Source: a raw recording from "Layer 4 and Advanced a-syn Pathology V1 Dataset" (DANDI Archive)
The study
Alpha-synuclein preformed fibrils, which seed Lewy-like aggregates, were injected into mouse primary visual cortex (V1). Neuronal calcium was then imaged in vivo to follow layer 4 activity 3-6 months later and, in another mouse line, activity at an advanced stage of pathology.

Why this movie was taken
It is one of many runs in that collection, not chosen for its content. It shows V1 of live Scnn1a-Cre:GCaMP8s mouse 1304, 3 months after injection; the file does not say whether fibrils or control material was injected. Two-photon imaging shows GCaMP8s, targeted mainly to layer 4 excitatory neurons; it brightens when they fire and does not label aggregates. The run is labelled DG, read as drifting gratings; stimulus times are not stored. Left: fluorescence, fixed contrast. Right: dF/F in the same field against each pixel's 30th percentile, 0% (black) to +72% (white); fine speckle is noise and embossed edges are tissue motion. The clip has 150 frames, 0.4 s apart (0-59.6 s), each averaging four raw frames taken at 10 Hz, so faster events are blurred. It is an excerpt (raw frames 204-803 of 1500), rigidly aligned and smoothed; bleaching is uncorrected. Spatial scale and depth are not recorded.

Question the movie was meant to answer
Which neurons, if any, change in calcium signal during the visual stimulation run, when, and how are any changes distributed across the field and over time?

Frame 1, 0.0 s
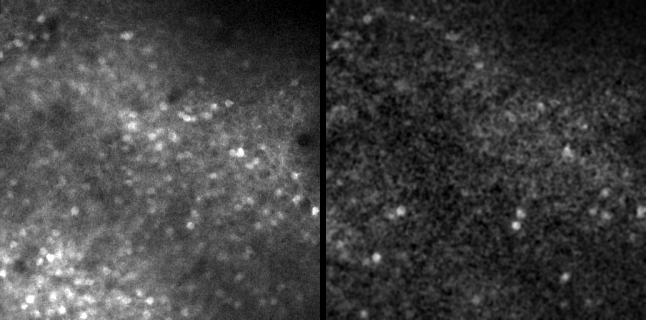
These are excitatory neurons of mouse V1, mainly in layer 4, the main cortical target of visual input relayed from the retina through the thalamus. When such a cell fires, calcium enters through voltage-gated channels and binds GCaMP8s. The sensor brightens quickly but dims more slowly as calcium is cleared, so each 0.4 s frame reports recent spiking, not single spikes. In mouse V1, drifting gratings typically drive the subset of cells tuned to that orientation, direction and retinal position, while inhibition keeps the rest quiet. The run can show how this population is recruited three months after injection, but neither treatment nor aggregates can be read from it.

The network is now sparsely active. Only a few scattered somata stand clearly above their own baselines in dF/F, including two adjacent pairs, while most labelled neurons are near rest. The crowded, bright group of somata in one corner contributes few of these signals, so its brightness probably reflects sensor expression, resting calcium or focal depth more than current firing. The faint, diffuse elevation in part of the field may be neuropil, from many dendrites and axons, or background. The clip opens about 20 s into the recording, so these cells may be mid-response or spontaneously active.

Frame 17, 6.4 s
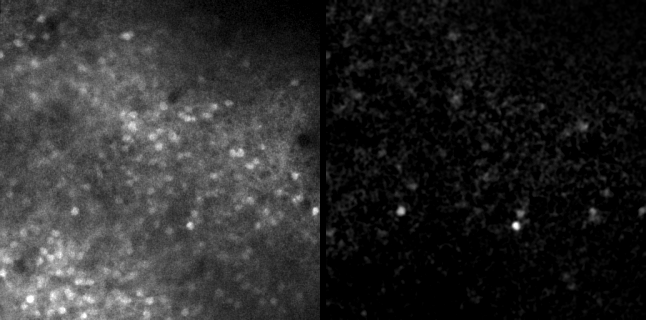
The active neurons keep largely individual time courses, although some of them fire together. Both members of the lower adjacent pair are bright by about 1 s and fade until 5.6 s, then jump within the same 0.4 s frame at 6.0 s. That rise needs fresh calcium entry, so a shared input probably drove both; the lower soma is still bright at 6.4 s, while the upper one has already dropped. Another soma stays elevated throughout, suggesting repeated spiking, while a neighbour above it rises by 2 s, peaks again near 4 s and is almost back to baseline by 6.4 s. A cell toward the right edge brightens at 2-3 s and then subsides. The neuron at the extreme right edge fires two separate bursts, near 0.4-0.8 s and 3.6-4.4 s, and a densely labelled corner neuron responds with the second, at 4.4 s. Differences in tuning or local input could produce this mixture, but without stimulus times spontaneous firing fits too.

The diffuse signal waxes and wanes, high near 0 and 4 s and very low by 6.4 s. Shared neuropil input is the likely cause, and the edge neuron's bursts fall on both crests. The densely labelled corner otherwise stays mostly quiet relative to its baseline.

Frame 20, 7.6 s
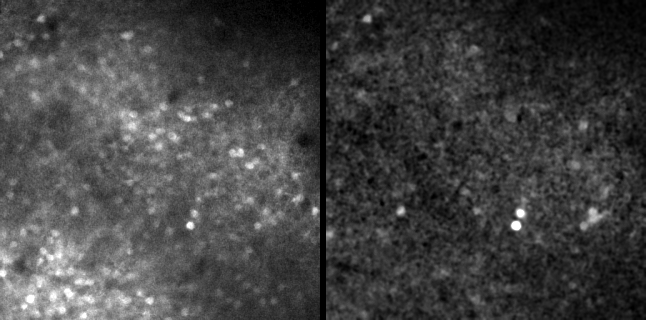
The adjacent pair is now strongly active together. The lower soma continues the burst that began at 6.0 s, while its partner, which jumped with it and then slipped back at 6.4 s, climbs over the next 1.2 s until both sit near the top of the dF/F range. A rise sustained over several frames implies continued spiking that brings in calcium faster than it is cleared. The common onset points to shared thalamic or local input, whereas the unequal climb shows that the two cells do not respond to it identically. A faint streak leading away from the upper soma may be its dendrite filling with calcium.

Toward the right edge, a small cluster also brightens, with a branched extension suggesting dendrites as well as somata. The isolated soma that had stayed elevated dips slightly at 7.2 s but is still clearly active at 7.6 s, so its firing probably continues.

The diffuse signal climbs across nearly the whole field, a little over three seconds after the last crest, consistent with rising neuropil activity from a stimulus or arousal. This does not show that most somata are firing.

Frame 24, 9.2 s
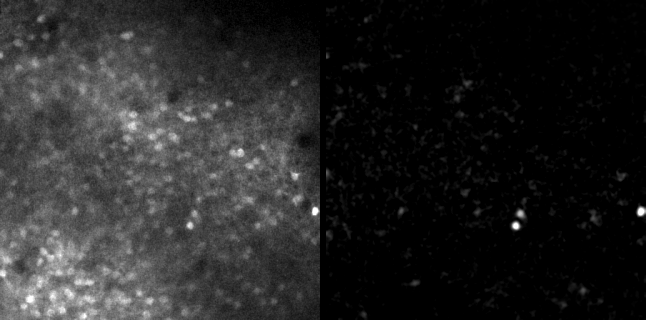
The extreme-edge neuron fires a third burst as the adjacent pair begins to wind down. It was near baseline at 7.6 s, brightens at 8.0 s, reaches the top of the dF/F range by 8.4 s and is still there at 9.2 s. Its earlier bursts began near 0.4 and 3.6 s, so its onsets are now spaced by about four seconds, as a repeating stimulus could produce. The corner neuron that fired at 4.4 s also responds again, peaking at 8.4 s. The pair stays strongly active until about 8.8 s. Then the upper soma fades more than the lower, probably because its firing slows and calcium clearance overtakes entry. The small branched cluster dims earlier, mostly by 8.4 s.

The diffuse signal crests at 8.0 s and collapses between 8.4 and 9.2 s, falling earlier toward the right and lower parts of the field. Shared neuropil input probably drops, as a stimulus or aroused state ends. The fine pattern of somata is unchanged through the drop, which argues against a large focal shift. The edge cell stays bright through it, so its response is not simply part of the field-wide change.

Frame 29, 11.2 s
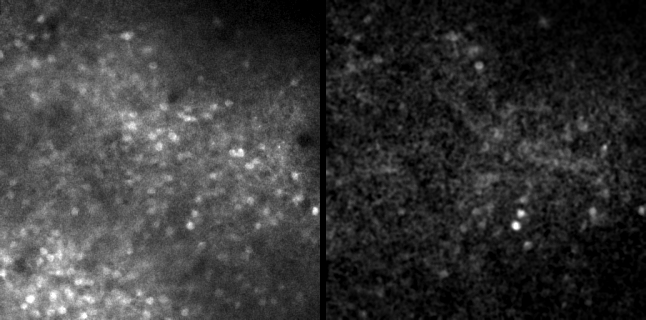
The network passes through a lull and is then recruited again. From 9.2 to about 10.4 s the adjacent pair dims and almost no other cell rises above baseline, except the edge neuron, which stays bright until about 10.0 s. At 10.8 s the diffuse signal returns abruptly across most of the field, and the pair re-brightens with it, lower soma first and upper soma more strongly by 11.2 s. These gains exceed the surrounding rise, so renewed spiking is likely. By 11.2 s other somata join, including one in the upper field, one just below the pair and, weakly, the small cluster toward the right.

The edge neuron instead keeps fading, as expected if its burst has ended and calcium is being cleared; it does not share this drive. The diffuse signal has crested near 0, 4 and 8 s and is now climbing again. A spacing of about four seconds could be set by repeated gratings, although fluctuating arousal remains possible at this stage. The lull dims bright somata and neuropil by a similar fraction while leaving their fine pattern intact, so a large focal shift is an unlikely cause.

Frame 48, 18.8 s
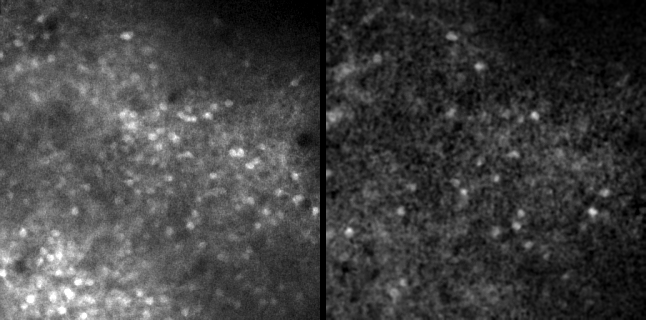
Activity takes on a repeating four-second rhythm, carried by different neurons on different cycles. A neuron at the edge of the densely labelled corner is strongly active at 12.4 s, nearly quiet by 13.6 s and just as strongly active again at 16.8 s. With its earlier peaks at 4.4 and 8.4 s, it has now fired on four successive cycles. The extreme-edge neuron and one member of a touching right-centre pair also rise near 16.4-16.8 s, whereas an upper-field neuron reaches the top of the range at 16.4 s without matching bursts on the earlier cycles. A mid-field soma peaks near 13 s and stays elevated to 16.4 s, which implies repeated spiking. As the early adjacent pair dims, it also separates: at 15.2 s only its lower soma is strong, so the two cells share some input but not all.

The diffuse signal follows the same beat, cresting near 12.6 and 16 s, collapsing by 17.6 s and returning by 18.8 s with many modest somatic signals. Such pacing fits gratings presented at a fixed interval. In layer 2/3 of mouse V1, neuropil responses to moving gratings are more reliable than those of single cells (PMC5519560), so a beat clearer in the diffuse signal than in most somata would be expected. Without stimulus times this remains an inference.

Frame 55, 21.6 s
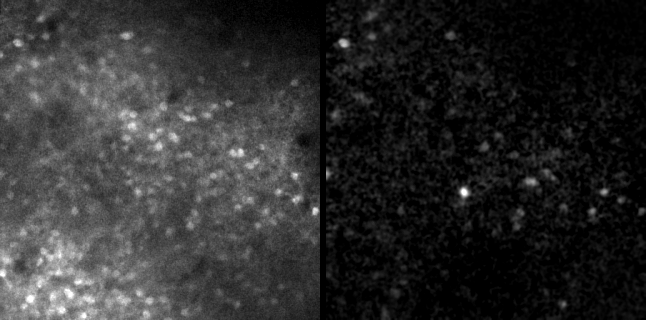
Activity contracts from many modest responders to a few strongly firing neurons. A mid-field soma, moderately elevated at 18.8 s, brightens through 20.0 s, reaches the top of the dF/F range by 20.8 s and holds there through 21.6 s. Calcium entry therefore kept pace with clearance, probably through repeated spiking. Around 20.8 s a soma to its right and the extreme-edge neuron also peak, but both fade by 21.6 s. The edge neuron's burst begins at 20.0 s, again on the four-second beat that it followed at the start. Two nearby right-field cells respond earlier: the lower is already bright at 18.8 s, the upper strongest near 19.6 s. An upper-left soma brightens at 20.4 s, dips and is bright again at 21.6 s.

The diffuse signal crests at 20.8 s and then collapses, most simply because shared neuropil drive has fallen. A soma in the central cluster looks darker than its surroundings at 20.8 s, but its own fluorescence barely changes, so it mainly fails to join the rise and is weak evidence for a focal shift. The mid-field cell outlasts the collapse, so its response is not merely a field-wide change.

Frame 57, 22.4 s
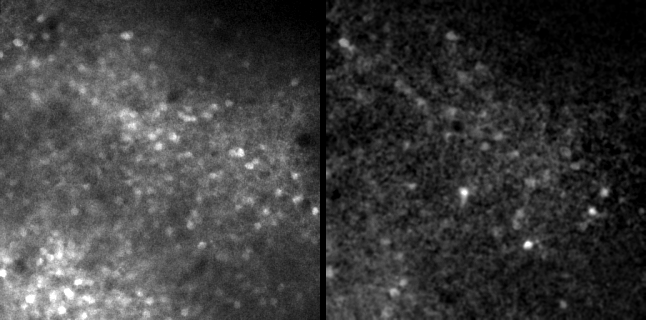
A neuron below and to the right of the mid-field cell is recruited again after a long silence. It fired near 2.4 s and has responded only weakly since; it is near baseline at 21.6 s, faint at 22.0 s and near the top of the dF/F range by 22.4 s, when its soma also emerges in the fluorescence. A rise this steep, far above its surroundings, suggests a burst of spikes. In the right field, the lower of two nearby somata also strengthens, while the upper changes little.

The mid-field neuron dips only slightly at 22.0 s and is still near its peak at 22.4 s, so its firing probably continues. A short streak below its soma becomes clearer and may be a dendrite carrying calcium, or one brought into focus. The active soma to its right stays well below its recent peak, as does the upper-left one.

The diffuse signal returns broadly at 22.4 s, perhaps through renewed neuropil input. The central-cluster soma that looks dark against it again fails to join rather than dimming itself, so these frames give little support for a focal shift.

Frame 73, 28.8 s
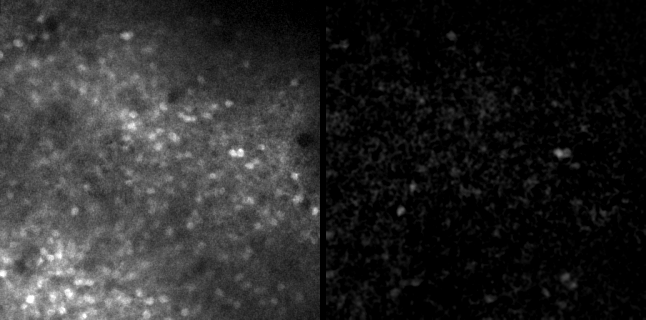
Firing passes from the earlier strong responders to other cells, some of them recurrent, then the network falls quiet. The mid-field neuron stays high through 23.6 s and fades by 25.6 s, while the cell below and to its right drops sooner, by 24.4 s; calcium clearance now probably outpaces entry in both. A soma left of the mid-field cell is bright near 23.2-23.6 s and again at 27.6 s, two bursts about four seconds apart. It also fired near 4 s, so it is not new. The corner neuron that burst on the early four-second cycles is briefly active again at 24.4 s.

A touching pair in the right-centre field is recruited unevenly: the right member brightens first, both are strong at 25.6 s, and the left dominates at 27.6 s. Both dip near 26.4-26.8 s. Since the dips reach or approach the surrounding level, a pause in firing is the simplest reading.

By 28.8 s the diffuse signal has collapsed, probably through reduced neuropil activity. The pair and one left-field soma, elevated since 25.6 s, remain weakly above baseline.

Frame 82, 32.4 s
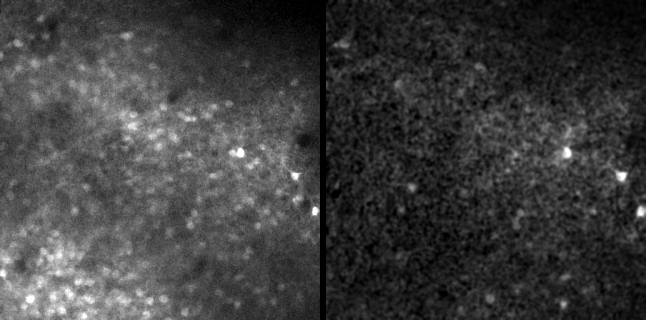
The network falls silent, then three right-field neurons are recruited almost together. By 30.0-30.4 s nearly every cell and the surrounding neuropil sit at or below baseline, deeper than the low at 28.8 s. Bright somata and neuropil dim by a similar fraction, about a fifth, and the fine pattern of cells is unchanged, so a large focal shift is unlikely and reduced shared activity is more plausible.

Activity returns by 31.2 s, first in a band across the lower and right field, with the left member of the touching pair leading. The diffuse signal covers most of the field by 32.0 s. The right member of the pair, a soma farther right and one at the extreme right edge begin to rise by 32.0 s and reach near the top of the dF/F range by 32.4 s, far above their surroundings. This suggests near-synchronous bursts from shared input. The time lies on the four-second beat, and the edge neuron and the pair's right member had both burst on several earlier beats, so the joint event is probably another stimulus-paced response. The pair's left member does not join, so its neighbour's burst is selective. Short extensions from two bursting somata may be calcium-filled dendrites.

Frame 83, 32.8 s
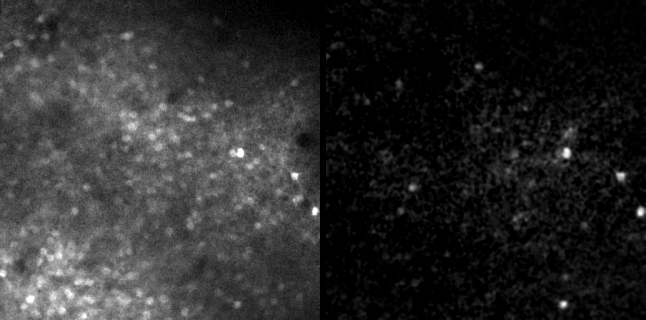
The three strongly firing neurons keep their calcium high while the activity around them collapses. Within 0.4 s the diffuse signal falls to near baseline across most of the field, leaving only a weak remnant in the centre-right. The right member of the touching pair and the extreme-edge soma stay near the top of the dF/F range, so their bursts were not part of the field-wide rise. The soma between them dims slightly and its thin process disappears. Thin dendrites generally clear calcium faster than somata, but a small focal shift could also hide the process and would help explain so abrupt a field-wide drop.

Recruitment continues elsewhere: a lower-field neuron, only modestly elevated at 32.4 s, becomes strongly bright, and an upper-field soma rises more modestly. Gains against a falling background suggest fresh spiking, lagging the trio, although refocusing could add to them. An upper-left soma fades with the diffuse signal.

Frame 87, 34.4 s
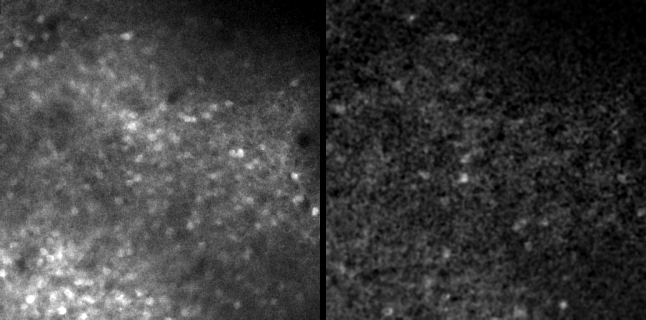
The bursting neurons stop firing and clear their calcium, and the network then restarts with different cells. From 33.2 s the right-field trio and the lower-field neuron dim together while the surrounding signal falls below baseline. The right member of the touching pair fades first, almost gone by 34.0 s; the other two of the trio and the lower-field cell remain faintly visible then. This gradual decline over more than a second fits calcium removal with little new spiking. A left-field soma follows a similar course. At 33.6 s almost nothing else is above baseline, the second such silence in about three seconds.

The diffuse signal returns weakly at 34.0 s, in the left and lower field, and covers most of the field by 34.4 s. A mid-field soma becomes moderately bright, with weaker ones around it, but the trio does not rejoin. Renewed shared input probably recruits other neurons, although a focal shift could explain part of this abrupt, field-wide rise.

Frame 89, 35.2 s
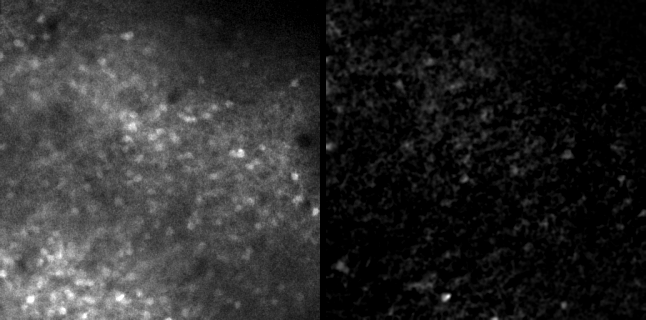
The restart at 34.4 s proves brief: the broad signal drains away within 0.8 s, while one neuron in the densely labelled corner becomes strongly active. That soma begins to emerge at 34.4 s, is clearly active at 34.8 s and stands out further at 35.2 s, when it is also visible in the fluorescence. Its persistence against a falling background suggests spiking rather than a share in the field-wide change. The tissue is also starting to shift at this point, however, and a second soma at the field edge below it appears in the same frame, so part of the step may come from cells moving into the imaged plane. A weaker soma near the left edge of the same corner also stays above baseline.

The mid-field soma instead fades steadily, as expected if firing slows and calcium is cleared. The right member of the touching pair becomes modestly elevated, perhaps through a few new spikes.

The diffuse signal falls most deeply in the lower and right field and lingers in the upper left. Shared neuropil input may be waning unevenly, but a slight tilt of the tissue could produce a similar pattern.

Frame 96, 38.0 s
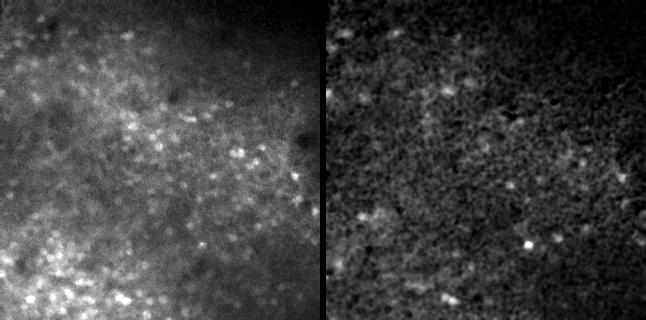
Firing in the densely labelled corner spreads from one neuron to its neighbour while the tissue moves, and scattered cells elsewhere are then recruited. The corner soma is near the top of the dF/F range by 36.0 s. By 36.8 s an adjoining soma has lit up with it, and the two form one elongated signal. They hold through 37.2 s and dim by 38.0 s, which suggests sustained spiking and then calcium clearance. Shared input or local excitation could link them. The corner neuron of the early four-second bursts also fires, at 36.0-36.4 s, together with a crest of the diffuse signal.

A soma in the upper right-centre field is bright from about 36.0 to 36.8 s, but embossed edges mark tissue motion then. The fine pattern of structures also drifts away from that of the first 34 s, so some newly bright cells may have entered the plane. A left-field soma, faint at 36.8-37.2 s, strengthens at 37.6 s beside a diffuse patch that may be its processes or local neuropil. At 38.0 s a lower-field neuron jumps to near maximum; it is the cell that burst at 2.4 and 22.4 s, so this is a returning responder.

The diffuse signal is low at 35.6 s, crests at 36.4 s, dips at 37.2 s and broadens again by 38.0 s as several upper-field somata brighten modestly, consistent with repeated shared input.

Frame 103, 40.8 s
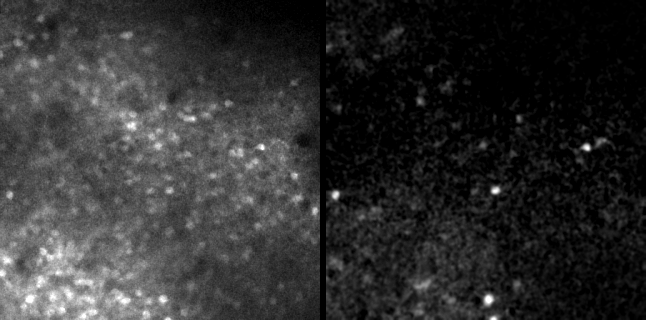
A broad bout of weak activity gives way to strong firing in a few cells. The diffuse signal spreads through 38.4-39.2 s as several upper and central somata brighten modestly, while the lower-field neuron fades steadily from 38.0 s, as expected when calcium clearance outpaces entry. A soma at the right end of the densely labelled corner takes over: it brightens at 38.8 s, peaks at 39.2 s and stays high to 40.8 s, so it probably keeps spiking. A cell just below it, at the field edge, had already brightened at 36.0 and 38.4 s and is strongest at 40.0 s.

The shared signal drops at 39.6 s, holds at a moderate level to 40.4 s and falls again by 40.8 s, lingering weakly toward the lower left. Against this fall, a mid-field neuron and a right-field one brighten from 40.4 s, and a left-edge neuron, weakly active near 37 s, becomes strong at 40.8 s, suggesting fresh bursts independent of the field-wide change. The right-field cell lies well apart from all three neurons that fired together at 32.4 s, so it is a different cell. A thin signal beside it could be a process or a neighbouring soma. Tissue motion continues in this interval, so entry of new cells into the plane could add to the apparent recruitment.

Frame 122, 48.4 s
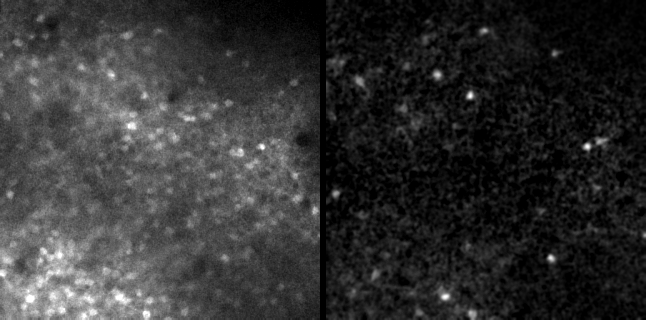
The network drops into another deep lull, then a scattered set of neurons fires while the diffuse signal stays low. At 42.0 s nearly the whole field sits at or below baseline, and even the left-edge, mid-field and right-field cells are dim. Bright somata and neuropil both lose about a quarter to a third of their fluorescence, so shared activity has probably fallen. Mean fluorescence has also declined since the first half-minute, through bleaching or a small change of plane, which makes late diffuse activity look weaker than it is. The right-field neuron then reaches the top of the dF/F range at 43.2 s and the left-edge neuron near 44.4 s, probably through fresh bursts, while the mid-field cell barely recovers. The diffuse signal crests weakly near 44 s.

By 46.0 s two upper-field somata, a lower right-field neuron and the corner neuron that first lit up at 34-35 s are active together. Their elevation through 47.2 s suggests repeated spiking, selective rather than field-wide. At 48.4 s weak diffuse signal returns, again about four seconds after the last crest, and other upper-field somata brighten modestly.

The "extension" beside the right-field cell is nearly absent at that cell's 43.2 s peak yet strongest at 44.4 s, so it keeps its own time course and probably belongs to a neighbouring cell.

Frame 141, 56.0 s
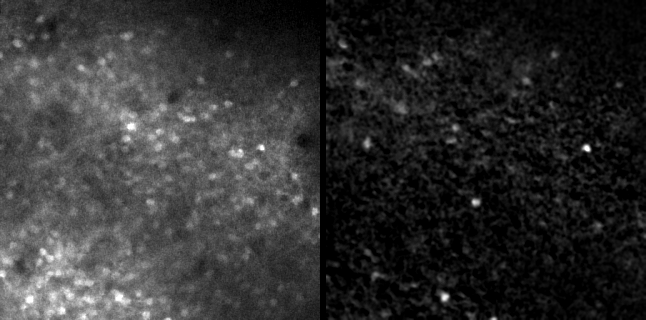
Two neurons now dominate the network, while other responders drop out. Through 49.6-50.0 s nearly everything goes dark, and even these two dim, the right-field neuron almost to baseline. By 50.8 s the right-field neuron is back at the top of the dF/F range and the corner neuron that first lit up at 34-35 s is close to it, so both have probably fired afresh; the upper-field pair and left-edge cell do not recover. Both leaders stay bright at 52.0 s. In the second collapse, at 53.6 s, they part: the right-field neuron falls to less than half its peak by 54.0 s and returns at 55.2 s, whereas the corner neuron dips only briefly and is near maximum again by 54.4 s. Continued calcium entry through the low is therefore clear only for the corner cell. These lows lie between diffuse crests near 48.4, 51.2 and 56.0 s, still roughly four seconds apart.

A lower mid-field neuron is strongly active by 54.8 s, probably a fresh burst, and eases by 56.0 s. Weak upper- and left-field signals then return amid embossed motion edges, so recruitment there is uncertain.

The right-field cell's "extension" is almost absent at 50.8-52.0 s, when its soma is brightest, further evidence that it is a separate cell.

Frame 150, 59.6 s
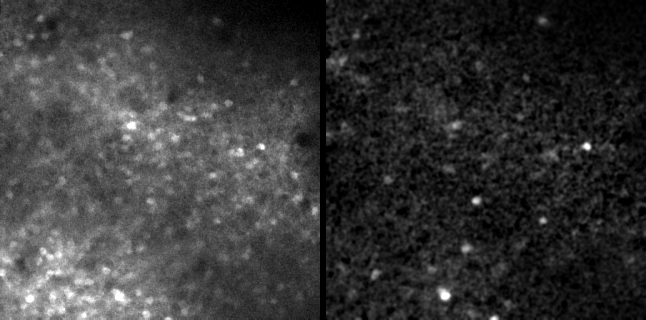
The network passes through one more lull, then rebuilds around its leading neurons and several new ones. At 56.8-57.2 s the right-field and lower mid-field neurons, already fading, reach a low as the diffuse signal collapses, while the leading corner neuron stays bright, probably still spiking. A second neuron, at the field edge below the corner, also becomes strongly active at 56.8 s. Reduced shared input could slow the first two, although tissue motion is visible in these frames. Weak upper-left signals persist, so the drop is uneven.

From 57.6 s the diffuse signal returns gradually. The right-field neuron is near maximum again by 59.2 s, the lower mid-field one is strong from 58.8 s, and the field-edge cell climbs with them, suggesting resumed firing. A soma left of the right-field cell is active at 58.4-58.8 s, then fades. Two lower-field somata hold moderate signals, and a neuron near the upper edge emerges at 59.2-59.6 s, probably fresh recruitment, though motion could contribute.

The clip ends with firing still sparse, but paced. The diffuse signal is rising toward the time at which a crest of its four-second cycle is due, as it has near most multiples of four seconds in this clip. That regularity points to the visual stimulus, even though the stimulus times are missing.

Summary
Excitatory neurons of mouse V1, mainly in layer 4, receive visual input relayed through the thalamus. Their spikes admit calcium, which GCaMP8s reports with a fast rise and slower decay. Over the minute, firing was sparse and passed between small groups of cells, but on a regular beat: the field-wide signal rose and fell about every 4.0 s, with crests near most multiples of 4 s.

Some neurons followed the beat. The extreme-edge neuron burst near 0.4, 4, 8.4, 16.4, 20.8 and 32.4 s, and a densely labelled corner neuron near 4.4, 8.4, 12.4, 16.8, 24.4 and 36.4 s. Others did not: an adjacent pair jumped together at 6.0 s, stayed strong to 8.8 s and brightened again at 11.2 s. Mid- and right-field neurons led at 20-28 s. At 32.4 s three right-field neurons peaked together, then cleared calcium over about two seconds. Two touching corner somata were bright at 36-37 s, and a lower-field neuron that had fired at 2.4 and 22.4 s burst again at 38.0 s. From about 50 s a right-field neuron and the first of those corner somata dominated.

The deepest lows of the diffuse signal (near 10, 30, 33.6, 42, 49.6 and 53.6 s) fell between beats. Bright somata and neuropil dimmed by similar fractions and the fine pattern of cells was kept, so large focal shifts are unlikely. Hemodynamic changes may contribute, but the population effect measured with GFP at running onset is only about 1% (PMC12119086), against roughly 13-31% here.

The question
The movie answers most of it. A scattered minority of neurons clearly change, across most of the labelled field including the dense corner, without a fixed focus or travelling wave. Responses last one to several seconds. About 24 of 151 active somata carry a 4.0 s rhythm over the first 40 s, against 2-5 at neighbouring periods. Such regularity strongly suggests pacing by the gratings, but without stimulus times it cannot be proved, nor can tuning be judged. Changes after 34 s are less certain, because the tissue shifts slightly then and does not return. The unknown injection and lack of an aggregate label prevent any conclusion about alpha-synuclein.

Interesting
1. The 4 s cycle is probably the stimulus cycle. It also appears in five other runs of this dataset, from this mouse and others. Counted from the start of each recording, the crest falls within about one second of the same phase in all six, as an externally triggered sequence would produce. Confidence is high for the rhythm, moderate for its cause; a shared equipment rhythm is less likely, because single neurons burst on it far above their surroundings. Recovered stimulus times would settle it.

2. Neurons use the cycle differently. The edge and corner neurons fire on many cycles, others on one or two, and the early pair diverges from the beat and, at 15.2 s, from each other. Different orientation preferences could explain this, and the overall pattern of active cells is most similar about 12 and 20 s apart, perhaps because a grating repeats. Confidence is low, as the clip is short. Tuning curves from the full run would test it.

3. The cast of active cells changes after 34-41 s: several early responders fall silent and others become bright for the first time. Fading of some cells began earlier, but structures outside the active cells also change slightly and lastingly from 34 s, with visible motion to 41 s. A small axial displacement, perhaps from movement of the animal, may explain part of the turnover. Confidence is moderate. A calcium-independent reference channel, volumetric imaging and running records would separate recruitment from movement.

